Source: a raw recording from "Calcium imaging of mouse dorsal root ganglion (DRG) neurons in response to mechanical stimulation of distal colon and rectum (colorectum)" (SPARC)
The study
The authors record mouse dorsal root ganglion (DRG) neurons while stimulating the attached distal colon and rectum mechanically or chemically, to map colorectal sensory neurons across thoracolumbar and lumbosacral ganglia.

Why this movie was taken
It is one of many recordings made to find which neurons respond to each stimulus; nobody chose it for what it shows. It films a live ex vivo T13 ganglion, still connected to the colorectum, from mouse 20200910 (saline group; sex and age not given). VGLUT2 sensory neurons express GCaMP6f (brighter when calcium rises); widefield. The stimulus, read from the file name, is graded distension (15 to 60 mmHg); onset times are not recorded. "Lyr1" is not explained, perhaps a focal layer. Left: fluorescence as deposited, reduced in size. Right: same field, aligned, showing each spot's rise over its baseline relative to its surroundings (black none, white 8%), lightly smoothed. The right panel hides field-wide changes; movement, focus shifts or debris can light it up, and rings or crescents during shifts are probably dust. 175 frames, one in 7 of 1225, so brief events can be missed; no time stamps (complete recordings in the series last about 30 to 35 s). Scale not recorded.

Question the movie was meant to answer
Do any neurons in this ganglion change their calcium signal during colorectal distension, and if so, where and when?

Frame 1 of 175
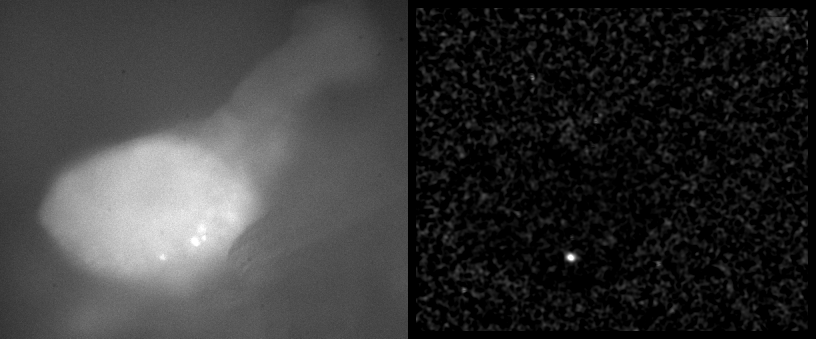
This T13 dorsal root ganglion packs sensory cell bodies into an oval body, with a nerve or root trunk leaving one end. Each neuron sends one axon branch to the periphery and another toward the spinal cord. At this level, a small share of the neurons is known to innervate the colorectum through the splanchnic nerves. Normally, stretch of the gut wall opens mechanically gated channels in their endings, and spikes travel up the axon and invade the soma, where voltage-gated calcium channels open. GCaMP6f in the VGLUT2 neurons brightens with that calcium, so graded distension should reveal which somata receive colorectal input, and perhaps at what pressure.

Most of the ganglion is quiet now: its diffuse glow is resting GCaMP6f blurred from many cells and shows no local rise. A few somata near the margin on the trunk side stand out, but the clustered ones are not above their own baselines, so they may simply hold more indicator or more resting calcium. The exception is a solitary neuron just apart from them, already well above its baseline. It may be firing spontaneously, responding to distension already under way, or decaying from earlier activity; with no recorded onset, this frame cannot separate these.

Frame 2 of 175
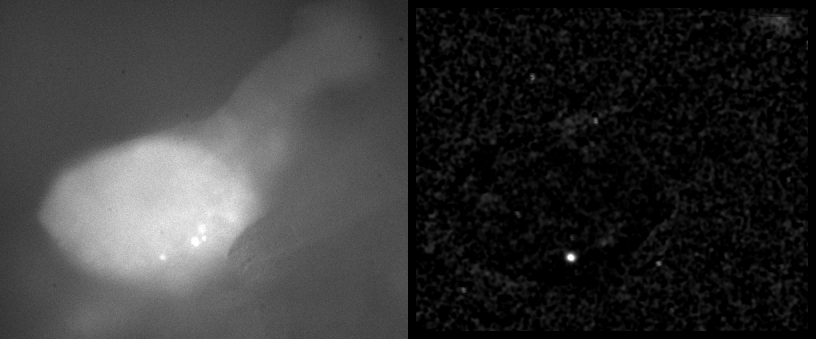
The solitary neuron is still holding its calcium well above baseline, and no other soma has clearly joined it. If this recording lasts about as long as others in the series, only about 0.2 s has passed. Persistence over so short a time fits either continued spiking or slow calcium clearance from a soma after an earlier burst. The neuron is at the 8% display ceiling, so a small rise or fall would not show.

One of the clustered neurons nearer the trunk has a very faint, diffuse signal, and the ganglion's margin brightens just as weakly along a line. The ganglion has not moved between these two frames, so neither marks a gut stretch. A faint outline of the whole edge suggests that the ganglion simply sits at a slightly different position or depth from the one that sets its baseline, and I would not count the clustered cell as responding.

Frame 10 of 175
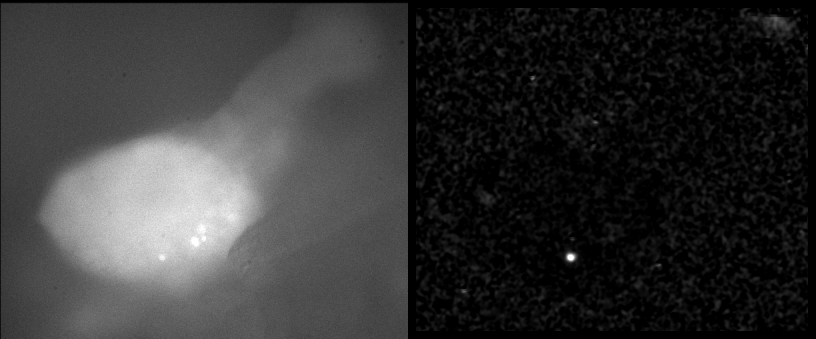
The ganglion is pulled to a new position at the end of this interval, probably by the first distension step. Over frames 8 to 10 the dust and the image border shift together while the ganglion stays in place, so the deposited movie has evidently been stabilised on tissue that really moved. Other distension recordings in the series shift at the same frame number, as expected if one timed protocol drives them. In related work the pressure steps were valve-controlled by computer and lasted 5 s each [PMC6513768]. The link to pressure is still an inference.

No soma visibly takes up calcium as the pull arrives. The solitary neuron keeps its load, now for about 1.5 to 2 s. In DRG neurons GCaMP6f can follow single spikes up to about 4 Hz [PMC6513768], so one brief spike before the movie is unlikely; continued firing or slow clearance of a large load would fit. Because it was loaded before the pull, this step did not start it.

A weak, compact patch toward the end opposite the trunk was present before the pull and stays. It could be a deep, out-of-focus soma with slightly raised calcium.

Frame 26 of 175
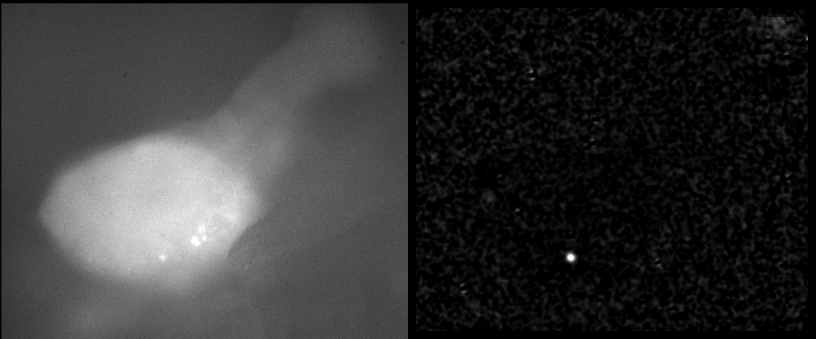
The ganglion stays displaced throughout this interval, so the gut is probably held at its first pressure step, yet no neuron clearly fires in response. The solitary neuron's calcium is unchanged: its signal remains at the display ceiling and its raw fluorescence does not dim, about 4 to 5 s in if the recording is of typical length. A load held this flat favours continued firing, or calcium entry by another route, over simple clearance, and it predates the pull.

The deep patch toward the end opposite the trunk strengthens slightly to a compact, soma-sized spot around frame 20, then weakens, while dust specks stay almost fixed. A deep neuron gaining and losing a little calcium during the step is possible, but the change is barely above noise, so it is only a candidate.

The clustered neurons stay bright but unchanged, as expected of cells with more indicator or higher resting calcium rather than new spiking.

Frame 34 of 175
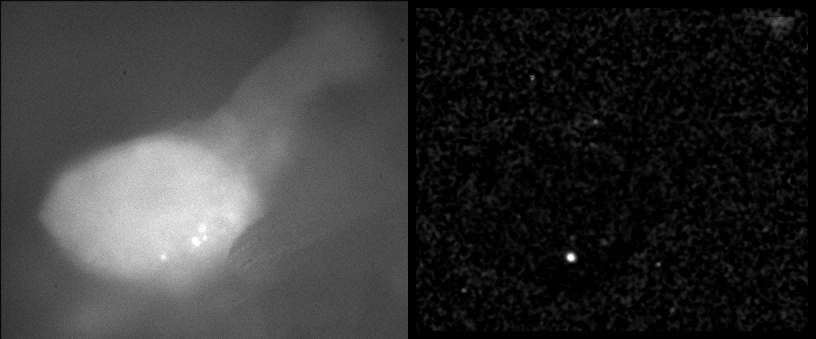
The ganglion moves back toward its starting position near the end of this interval, so the first distension step has probably ended. Paired dust specks merge into single spots over frames 32 and 33, inside and outside the ganglion, because the stabilised image returns with the tissue. The pull lasted about 24 frames, near the 5 s step of the group's published protocol [PMC6513768] if the recording is of typical length.

No neuron changes its calcium as the pull is released. The solitary neuron has been loaded for about 6 to 7 s and passes through both the start and the end of the pull without a step, which argues that its calcium does not depend on gut stretch. Continued firing or a sustained calcium load fits best.

The deep patch toward the end opposite the trunk goes on fading. It began to weaken before the ganglion moved back, so movement alone does not explain the loss; a deep soma slowly clearing calcium or a slow change of depth would.

The clustered neurons show no convincing rise.

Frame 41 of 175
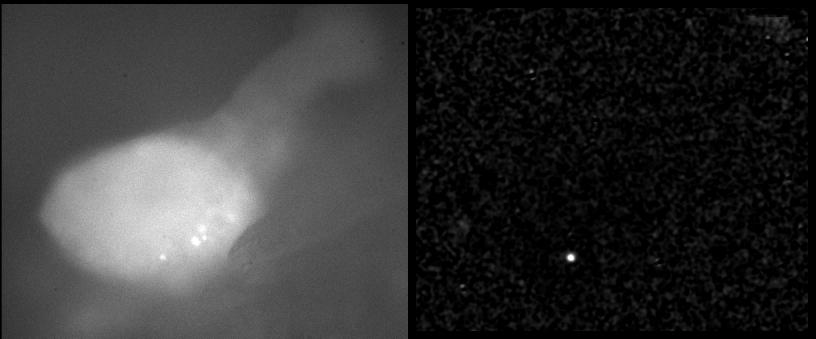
The ganglion is pulled again at the end of this interval, probably by the second distension step. Dust specks split at frames 40 and 41, about 1.6 s after the first pull was released, and the displacement is already larger than before. A second, stronger step of a graded stimulus would do this, though the pressure itself is not recorded.

The solitary neuron is still the only soma with clearly raised calcium. The area of its signal at the display ceiling shrinks slightly, about 7 to 8 s in if the recording is of typical length, as it would if the peak were coming down. Pumps and mitochondria clearing calcium after slower firing would fit, but so would a slight focus change, and the raw fluorescence hardly differs.

A faint patch appears close to the ganglion's tip with the pull. It lies nearer the margin than the earlier deep patch, which has nearly gone, so it is probably the displaced edge rather than the same soma. The clustered neurons show no rise.

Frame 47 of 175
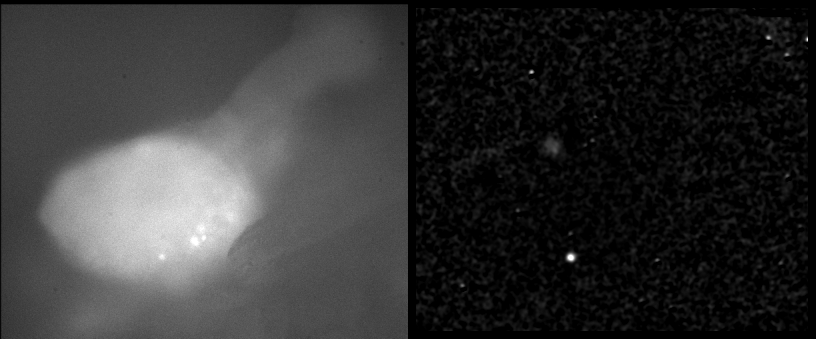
A second neuron takes up calcium just after the second pull on the ganglion, near the margin across from the solitary cell. A soma-like patch appears in the first frame of this interval, within about 0.4 s of the pull, climbs for roughly 1 s if the recording is of typical length, and persists. A spike train loading the soma through voltage-gated channels would rise like this, and its soft edge suits a cell below focus. The timing fits a colorectal afferent recruited by the second pressure step but not by the first, in other words one with a higher threshold. One coincidence does not prove it.

The raw fluorescence at the soma rises too, but a weak streak runs along the nearby margin, which the pull displaces. Movement across this bright edge could still supply part of the signal.

The solitary neuron remains at the display ceiling and does not respond to the pull. The clustered neurons show no rise.

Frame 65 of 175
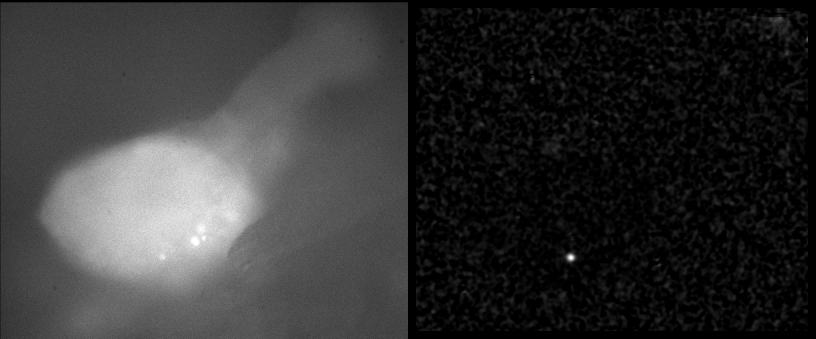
The second neuron rises to a higher calcium peak, then clears most of it while the gut is probably still distended. Its soma dips slightly, gains calcium again over about 1 s (if the recording is of typical length), holds the peak for roughly another second, then loses most of it over about 1 s from frame 58. The ganglion stays displaced through all of this, so movement cannot create the rise or the fall. A renewed burst that stops would fit. The fall comes more than a second before the ganglion is released, so either the afferent adapted to a held stretch or its firing was not set by stretch.

The ganglion moves back only in the last frame, when dust specks change form; the second pull has again lasted about 24 frames.

The solitary neuron's spot shrinks and its raw fluorescence dims, so its calcium is now falling. The fall is gradual and starts at no particular moment of the pull. The clustered neurons show no rise.

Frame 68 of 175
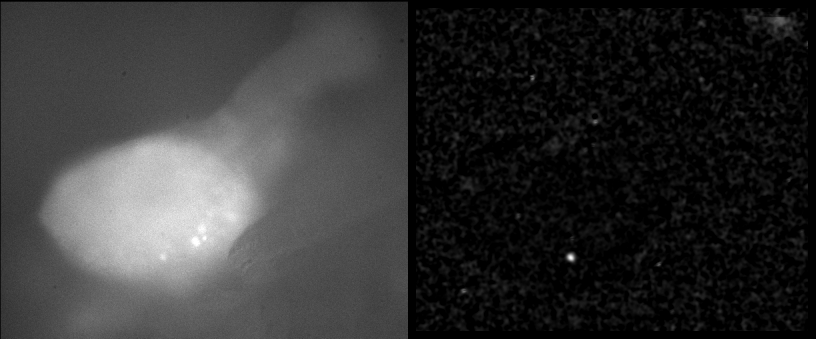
The ganglion rests between pulls, and no new neuron is recruited over these three frames, about 0.6 s if the recording is of typical length. The second neuron does not fire a clear new burst: its weak remnant blurs into a streak along the ganglion margin, then regathers slightly without approaching its earlier peak. Most of its calcium has therefore stayed cleared.

The ganglion is still creeping back after its release, so small changes at the edge are probably movement. A faint patch appears again toward the tip, but nearer the margin than the deep patch of the first seconds. It should be read as the moving edge, not as the same soma brightening again.

The solitary neuron keeps its calcium well above baseline with no clear further fall, so its clearance is slow or some firing continues. The clustered neurons show no rise.

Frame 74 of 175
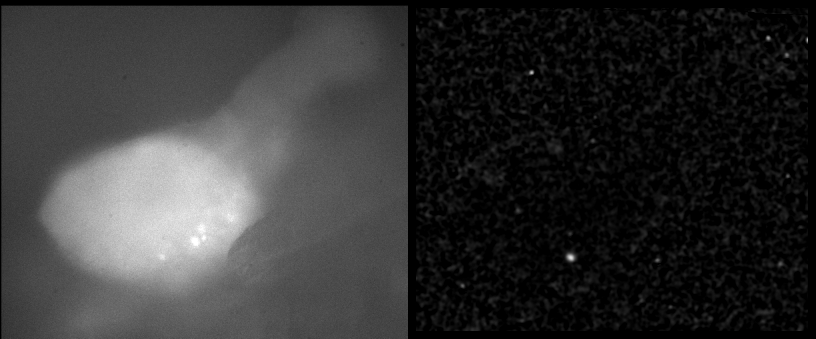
The second neuron takes up calcium again while the ganglion is at rest, so this activity does not need a held stretch. Its soft, soma-sized patch regathers over about 0.4 s (if the recording is of typical length), holds roughly as long, then falls back to a trace. The rise comes about 1 s after the second pull was released and is over before the next, which fits spontaneous firing or an after-discharge better than a response to pressure.

A deeper soma toward the end opposite the trunk probably starts to load at the same time. A diffuse patch gathers there from about frame 71, while the ganglion is still nearly motionless. It lies about one soma width from the deep patch of the first seconds, so it is probably a different cell. Its edge is soft and a margin glow lies beside it, so it is not secure yet.

The ganglion is pulled a third time only in the final frame, when dust specks sharpen and the blur at the trunk's far end vanishes.

The solitary neuron drops below the display ceiling and goes on dimming slowly. The clustered neurons show no rise.

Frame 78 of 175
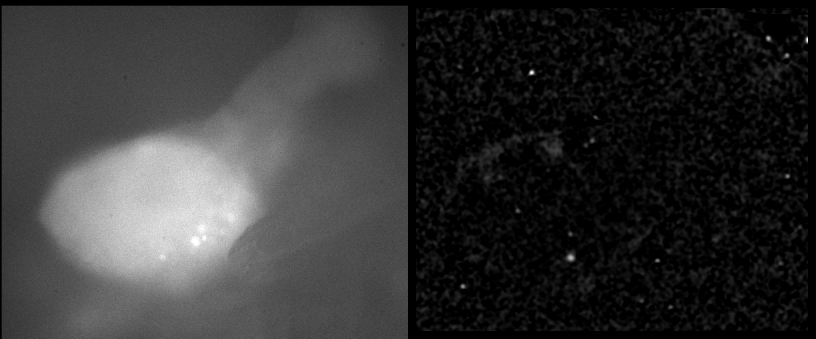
The third pull holds the ganglion, further displaced than before, and neither active neuron gives a clear response as it begins. The second neuron's patch strengthens only modestly. An arc lights up along the adjoining margin with it, and a faint streak appears along the margin across the ganglion, so displacement of the bright edge could account for most of this. If distension had driven its earlier rise, a stronger step would be expected to bring at least as prompt a burst; none appears within the first second, if the recording is of typical length.

The solitary neuron goes on losing calcium: its signal, already below the display ceiling, falls further and its soma dims in the raw fluorescence. The decline continues a trend begun before this pull, so it is clearance after firing slowed or stopped rather than an effect of the step.

The deep patch toward the end opposite the trunk persists beside the arc. It gathered before the pull, so movement alone does not explain it. The clustered neurons show no rise.

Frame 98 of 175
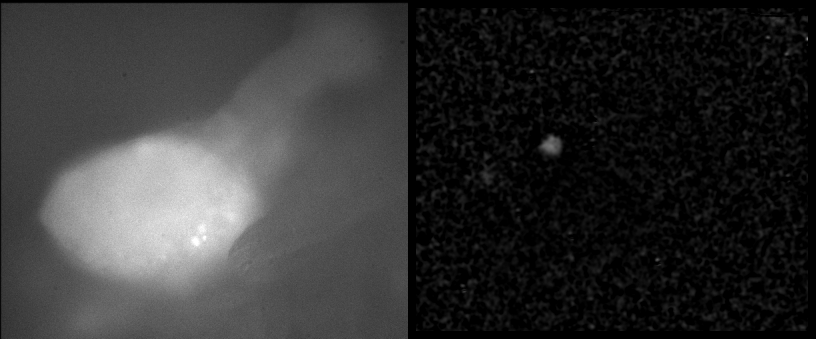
The second neuron gives its strongest activity yet, but late in the third pull. It starts to load about 1.8 s after the pull began, climbs for about 1.5 s and then holds its calcium for roughly 1.6 s (if the recording is of typical length). The ganglion's position is steady during the rise, and when the pull is released in the last frame and the margin arc vanishes, the soma stays as a compact, isolated spot. The calcium rise is therefore real. Its plateau suggests firing that balances entry against clearance, but the long delay fits a stretch-gated burst poorly.

The solitary neuron meanwhile loses most of its remaining excess calcium in a smooth decline over several seconds, as expected of clearance after firing slowed or stopped. Opposite changes in the two somata argue against a uniform focus change.

The deep soma toward the end opposite the trunk keeps its signal both during the pull and after the release. A position effect should have reversed, so a third neuron with raised calcium is now likely. The clustered neurons show no rise.

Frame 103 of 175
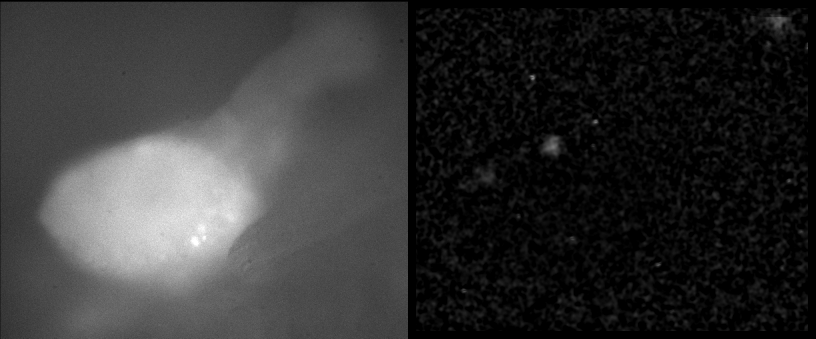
The second neuron keeps its calcium high although the ganglion has returned to rest, so its firing outlasts the pull. The signal reaches its highest level in the first frames of this interval, then slips and loses its crisp edge over the rest of it, about 1 s if the recording is of typical length. Slower firing would let clearance overtake entry this way. An afferent that simply reported wall tension should have fallen silent at the release; an after-discharge or spontaneous bursting fits better.

The deep soma toward the end opposite the trunk is at its clearest so far, at rest and without the margin arc. Its calcium has now stayed raised for about 6 s. That favours a third neuron with steady firing or slow clearance over an effect of the pull, though a slow change of depth is not excluded.

The solitary neuron does not reload with calcium, and the clustered neurons show no rise.

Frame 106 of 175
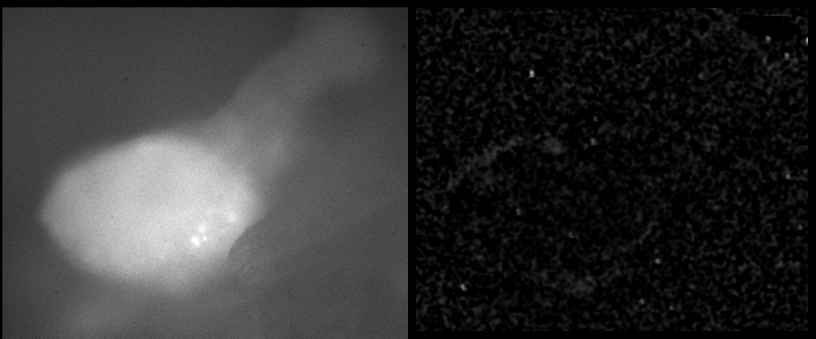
The second neuron unloads its calcium just before the ganglion is pulled a fourth time. Its soma holds its level for one frame, then dims over the next two to a faint remnant, within about 0.4 s if the recording is of typical length. The raw fluorescence has already dropped in the frame before the pull, so firing probably stopped on its own and clearance did the rest; the movement can only blur the last part of the fall.

The pull comes in the last frame and is the largest so far. The dust and image border jump together while the stabilised ganglion stays in place, and faint arcs outline both its long margins, with a diffuse glow near the clustered neurons. All appear at once with the jump, so I read them as the displaced bright edge rather than recruitment. A fourth, stronger pressure step is the likely cause, and no soma loads as it arrives.

The solitary neuron does not reload. The deep soma opposite the trunk now blends into an arc and is hard to judge.

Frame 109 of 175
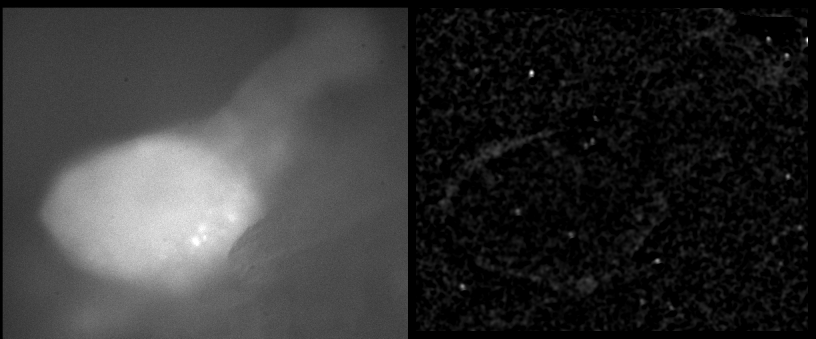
The strongest pull on the ganglion drives no visible spiking in the second neuron: its last excess calcium goes on clearing over about 0.6 s, if the recording is of typical length. The displaced margin adds little at its soma, so the earlier, much larger rises there were not made by movement. Silence during what is probably the highest pressure is hard to reconcile with a stretch-coding afferent, unless its ending had adapted or been inactivated by earlier steps.

The diffuse glow on the margin near the clustered neurons gathers into a soft, soma-sized spot and holds. It appeared in the same frame as the displacement, without the ramp that a loading soma should show, and arcs run into it. Weaker glows occupied the same place during the earlier pulls. The displaced bright edge remains the likelier source, although a deep neuron excited by stretch is not fully excluded.

The deep soma opposite the trunk remains faint beneath its strengthened arc. The solitary neuron does not reload.

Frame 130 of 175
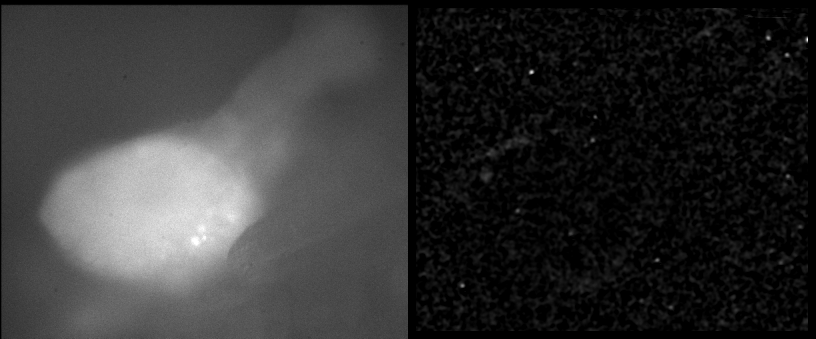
The ganglion stays displaced by the strongest pull for almost all of this interval, roughly 4 s if the recording is of typical length, and no neuron clearly takes up calcium. The solitary and second neurons both stay unloaded, so what is probably the highest distending pressure does not reactivate either. That weakens the case for the second neuron as a pressure-coding afferent.

The soft spot near the clustered neurons holds while arcs follow the ganglion margins, and fades with them when the ganglion starts back in the last frame. Its level follows the displacement itself, as an edge effect should; a neuron would need some time to load and clear.

The deep soma toward the end opposite the trunk stands out again as a compact spot beside a shortened arc. In the raw fluorescence its contrast has stayed raised all through the pull, so the release uncovers it rather than exciting it. A third neuron with calcium held high for more than 11 s would fit, by tonic firing or very slow clearance.

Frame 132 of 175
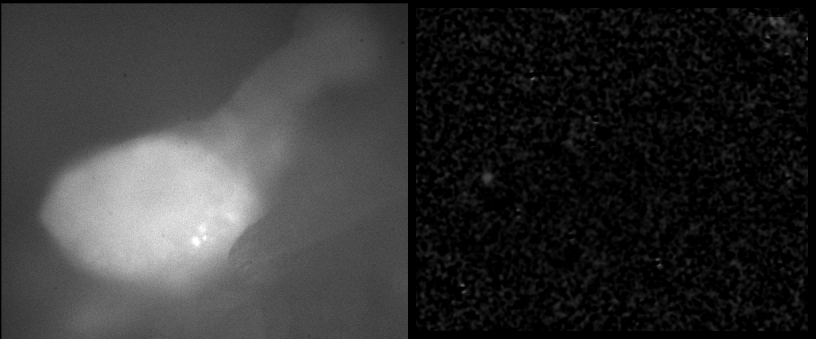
The deep neuron toward the end opposite the trunk keeps its raised calcium as the ganglion returns to rest. Its soft, soma-sized spot stays in place and becomes more isolated over about 0.4 s (if the recording is of typical length), while the neighbouring arc and the faint glow near the clustered neurons fade away. Its raw contrast hardly changes, so this is the displaced margin withdrawing from around a cell that was already loaded, not a new burst at the end of the pull.

The ganglion is not yet still: it creeps back more slowly than after earlier pulls, and dust specks fade and split into pairs as it does. A slow return after the largest pull would suit stretched, viscoelastic tissue or a gut emptying gradually, but that is a guess.

The solitary and second neurons do not reload, so release of the strongest pull evokes no visible off-response in either.

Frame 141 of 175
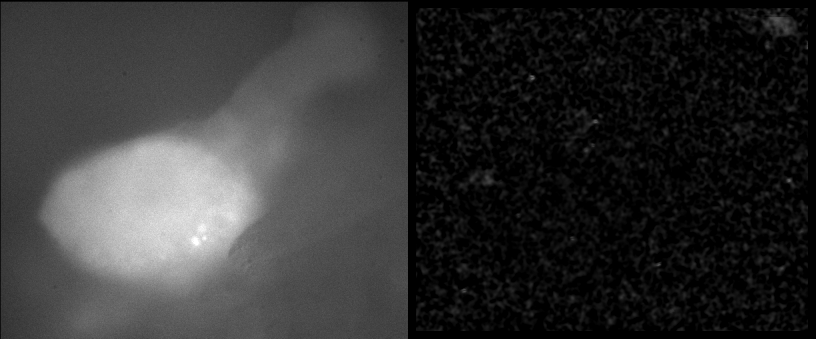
The solitary neuron probably takes up a little calcium again after the last pull. Its soma brightens weakly at about frames 136 to 141, in both the raw and the baseline-relative signal, to roughly a sixth of its starting excess, then starts to fade. The episode lasts about 1 s if the recording is of typical length. A few spikes would do this, and with the ganglion almost back at rest they look spontaneous. The ganglion is still settling, so part could be positional.

The deep neuron toward the end opposite the trunk keeps its raised calcium. Its compact spot softens into a lobed patch extending toward the ganglion's tip as specks merge, but the raw contrast at the soma does not fall. The change of outline is therefore a small position effect on a steady signal; a second deep soma beside it is possible.

The smudge near the trunk base stays close to noise. The second neuron does not reload and the clustered neurons show no rise.

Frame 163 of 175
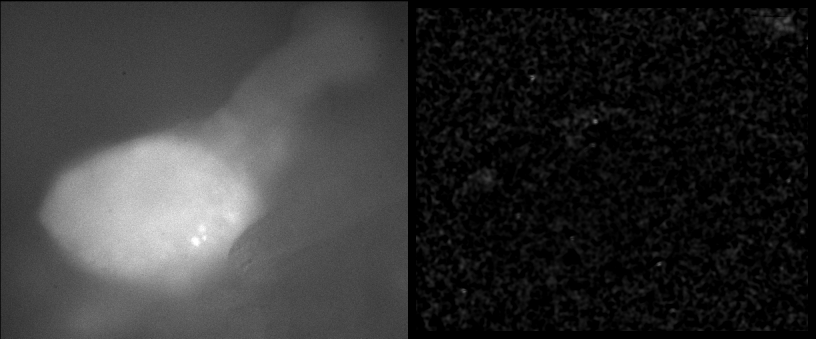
The ganglion stays at rest through this interval, about 4 s if the recording is of typical length, and is not pulled again, so the distension series has probably ended. The solitary neuron's small reload dies away in the first frames, the second neuron stays unloaded, and the clustered neurons stay bright without a clear rise.

The deep neuron toward the end opposite the trunk holds its raised calcium, flickering between a lobed and a rounder form without a clear rise or decay. A soma loaded by one burst should have dimmed by now, so this flat course suggests tonic firing or a lasting calcium leak. A slow change of depth that brought the cell nearer focus is not excluded, because the ganglion has not returned exactly to its first position.

The smudge near the trunk base comes and goes, and in the last frame it stretches faintly along the ganglion margin. That shape suggests slight displacement of the bright edge rather than a soma taking up calcium.

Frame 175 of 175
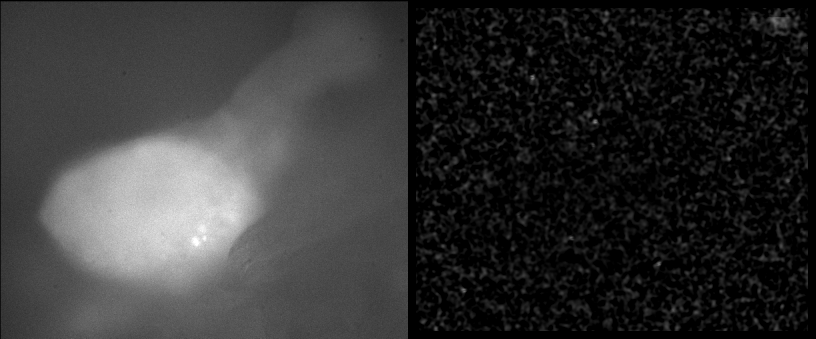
The ganglion ends the recording at rest and without visible recruitment. Over these last 2 s or so (if the recording is of typical length), the solitary and second neurons do not reload with calcium, and the clustered neurons stay bright, which still fits more indicator or higher resting calcium. They are too bright for the raw display, so a small rise in them would be hard to see. The deep neuron opposite the trunk keeps its raised calcium; it seems weaker in the final frame, but noise rises across the whole field there, so this is not clearance.

Across the movie, the solitary neuron unloaded calcium it already held at the start, the second fired in repeated bursts mid-recording before falling silent, and the deep one probably gained calcium mid-recording and kept it. A fainter deep patch beside it faded early. The ganglion was pulled four times, each time further, and none of these neurons followed the pulls. The second, which first loaded just after the second pull, is the best candidate for a distension-sensitive afferent, but spontaneous firing fits its later bursts better.

